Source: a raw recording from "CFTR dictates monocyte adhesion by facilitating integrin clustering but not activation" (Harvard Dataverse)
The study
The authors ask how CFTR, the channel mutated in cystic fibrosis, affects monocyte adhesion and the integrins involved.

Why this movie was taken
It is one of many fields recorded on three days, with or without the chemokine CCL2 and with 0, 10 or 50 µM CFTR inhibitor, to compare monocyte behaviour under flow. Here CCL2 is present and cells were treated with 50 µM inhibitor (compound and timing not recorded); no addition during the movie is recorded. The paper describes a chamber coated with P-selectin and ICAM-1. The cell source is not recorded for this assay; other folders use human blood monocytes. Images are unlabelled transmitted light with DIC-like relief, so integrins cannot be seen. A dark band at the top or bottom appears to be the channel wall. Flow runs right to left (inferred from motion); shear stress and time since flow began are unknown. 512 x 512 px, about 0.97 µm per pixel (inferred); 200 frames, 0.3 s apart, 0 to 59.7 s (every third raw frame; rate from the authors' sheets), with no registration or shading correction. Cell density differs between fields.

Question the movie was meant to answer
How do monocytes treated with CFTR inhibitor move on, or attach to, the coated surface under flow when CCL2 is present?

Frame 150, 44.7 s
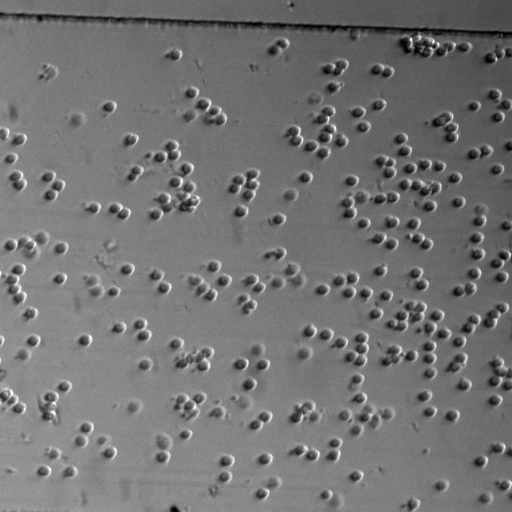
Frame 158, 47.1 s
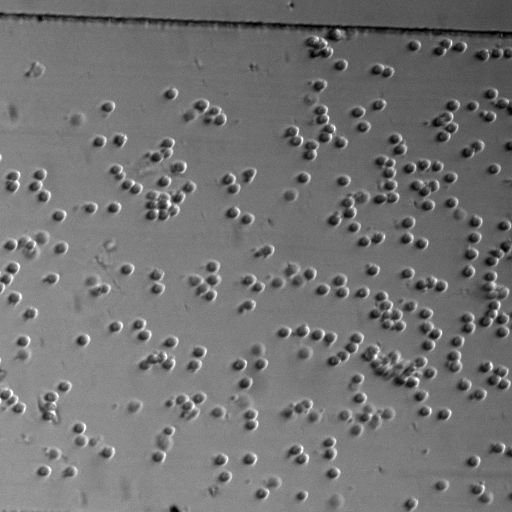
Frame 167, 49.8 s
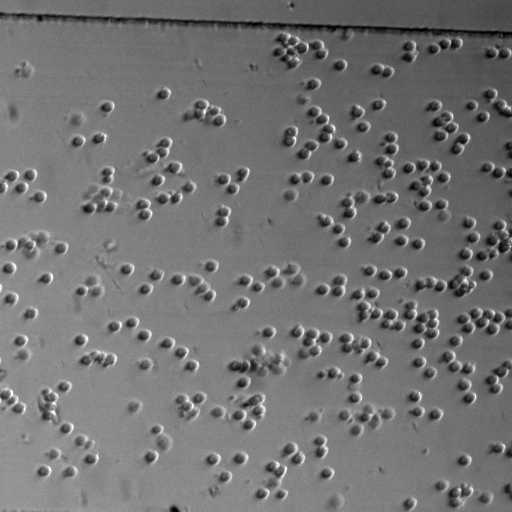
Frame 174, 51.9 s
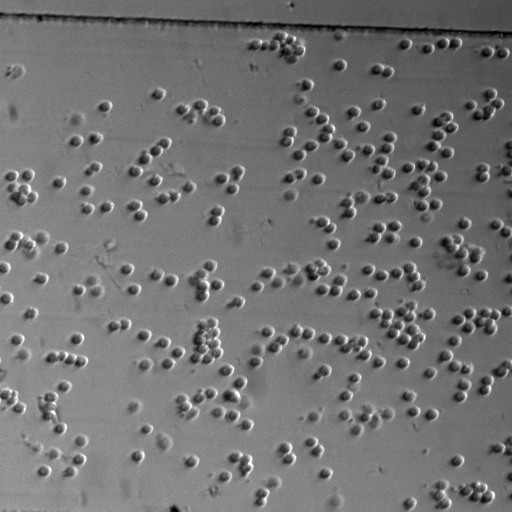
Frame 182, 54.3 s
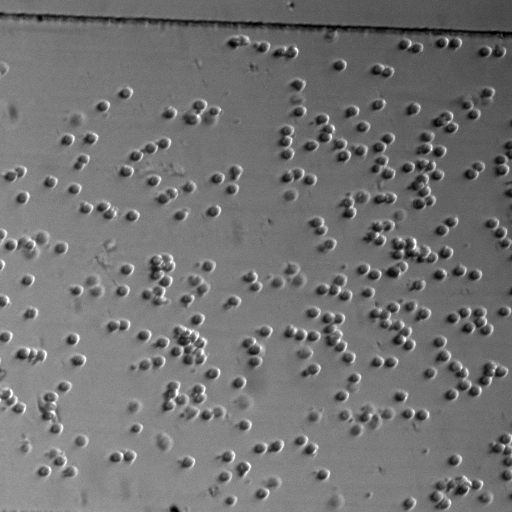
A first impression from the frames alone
A pale cell rolls in already pale, then stops beside held cells. The notes ask whether fixed pale cells are flattened after firm attachment or simply look different. By my reading of the sheets, one pale, low-relief cell appears near the upstream edge by 42.6 s and advances steadily at roughly 5-10 µm/s, somewhat faster near 55 s. It is almost motionless beside held cells from about 57 s to the end. It looks equally pale before and after stopping, so paleness here is not a result of arrest-driven spreading. Inference: some fixed pale cells may belong to a distinct subset (another leukocyte, a damaged or swollen cell, or a cell of different refractive index) that both rolls and arrests. The final stop lasts only about 3 s.

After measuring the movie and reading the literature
Pale cell rolls in, stops against held cell
One unusually faint cell was already faint when it rolled into view and kept that faintness until it came to rest touching a stuck cell, so stopping and spreading did not make this cell faint.

What could not be tested comes first: viability, lineage, focus, full-rate frames and what happened after the last frame. The cause of paleness and of the stop are therefore inferred. The test that contact slows the cell was run and came out against it.

The claim kept is narrow: one cell of one was already pale when it rolled in and stayed so to its stop. It enters at frame 141 and was followed to frame 200, at 9.3 um/s on average, faster than most rollers (median 3.1). Its relief is 0.43-0.49 of a typical cell in travel, and 15-20% lower once stopped, where a held cell overlaps it. Its bright-to-dark distance is near normal. Arrest-driven spreading did not make this cell pale.

It ended one cell diameter upstream of a held dark cell. Obstruction is my preferred reading at 65%, no more. Before the stop it moved as fast in contact (8.4 um/s, 30 frames) as free (8.6, 19 frames), and passed one of the two cells met directly downstream. The final stop is only 2.4 s within 3 px. 'Both rolls and arrests' thus remains unproved: rolls, yes; arrests on its own account, cannot tell.

Other pale cells roll: about four more here and several in field 1 of the same run, some smooth and ghost-like, some ragged with fragments. Damaged or leaky cells are a natural guess, without a test. None of these was seen to stop lastingly. I found none in the three fields without CCL2, but my screen caught the target itself in only 5 of 58 frames, although it recovered 70-94% of isolated synthetic pale cells. Field, density and time are confounded, so no treatment effect is claimed.

It says little about the fixed pale cells. Of 53 long-still tracks in the main movie, 22 are below 0.8 but nearly all above 0.6; about one real cell comes near the target. None lost over 30% relief in this movie, yet 4 of 72 did in NA field 5, uninspected.

Could processing produce it? The paleness and the stop are visible in unfiltered frames, with drift <=0.1 px. Keeping every third frame could hide a brief detour but steps stay below a cell diameter. Shading is unlikely, as dark cells beside it have normal contrast.

The nearest opened paper, PMC3281875, describes retention of moving tumour cells by adherent neutrophils. What is left is one faint cell doing something similar. The source paper was not readable. The practical point is a caution: a stopped faint cell should not automatically be scored as an arrested monocyte.

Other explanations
1. Paleness caused by arrest and spreading: rejected for this cell (<3%), pale about 15 s before the stop. Not settled for fixed cells.
2. Another leukocyte class: 20%. Labelling needed.
3. Out-of-focus normal cell: 10-15%. Its relief stays steady while touching surface cells and its bright-to-dark distance is near normal, but no focal stack exists.
4. Own integrin-mediated arrest that happened beside a held cell: 35%. The stop is cut off by the end of the movie.
5. Two pale cells joined: 2%.
6. Same class as the fixed pale cells: weak. In the main movie 22 of 53 long-still tracks have relief <0.8, mostly 0.63-0.80; 3 are <0.6, two of these being the same cell (0.54, 0.57) and one debris (0.40). So about 1 fixed cell approaches the target's 0.47, and the fixed pale neighbour is 0.74. One fixed cell could still belong to the class.

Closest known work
Nearest opened: PMC3281875 (passages): moving melanoma cells collide with adherent neutrophils and are retained under flow, tending to be captured on the downstream side. Same: a moving cell is retained by an adherent one. Differs: tumour cells; here the stop is on the upstream face. Left as new: only that the stopped cell is optically faint beforehand, in one cell.
PMC13685610 (passages): related monocyte adhesion work with viability staining; no optical subclass in passages shown.
PMC5434452 (passages): monocyte rolling and adhesion on collagen; no optical subclass in passages shown.
PMC5663538 (opened, no match for fixed, viability, dead): rolling persistence on P-selectin.
PMC8869820 (abstract opening only): leukocyte refractive index by label-free phase imaging, no adhesion.
That selectin rolling does not need a living cell is my general knowledge; no search here returned a paper for it.

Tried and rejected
Automatic tracking drifted to neighbours and was discarded. An absolute contrast limit failed for low-contrast NA field 5 and was replaced by a limit relative to each movie. Of the 11 main-movie 'pale mobile' segments, several are pieces of the same cells, two look like small cells or fragments, and one ((122,133)->(78,120)) is a linking error ending on a fixed pale cell. My first draft argued that contact had slowed the cell earlier (frames 160-173); a check contradicts this and it is withdrawn. It also counted field 4 as a repeat; withdrawn after a check.
Went against 'fixed cells never become paler': in NA field 5, 6 of 72 long-still tracks lost >25% relief (4 lost >30%); not inspected, could be focus, shading, overlap or spreading.
Not possible here: raw 10 frames/s, focal stack, viability dye, lineage labels, longer recording. Not done: how often normal cells stop on held cells.

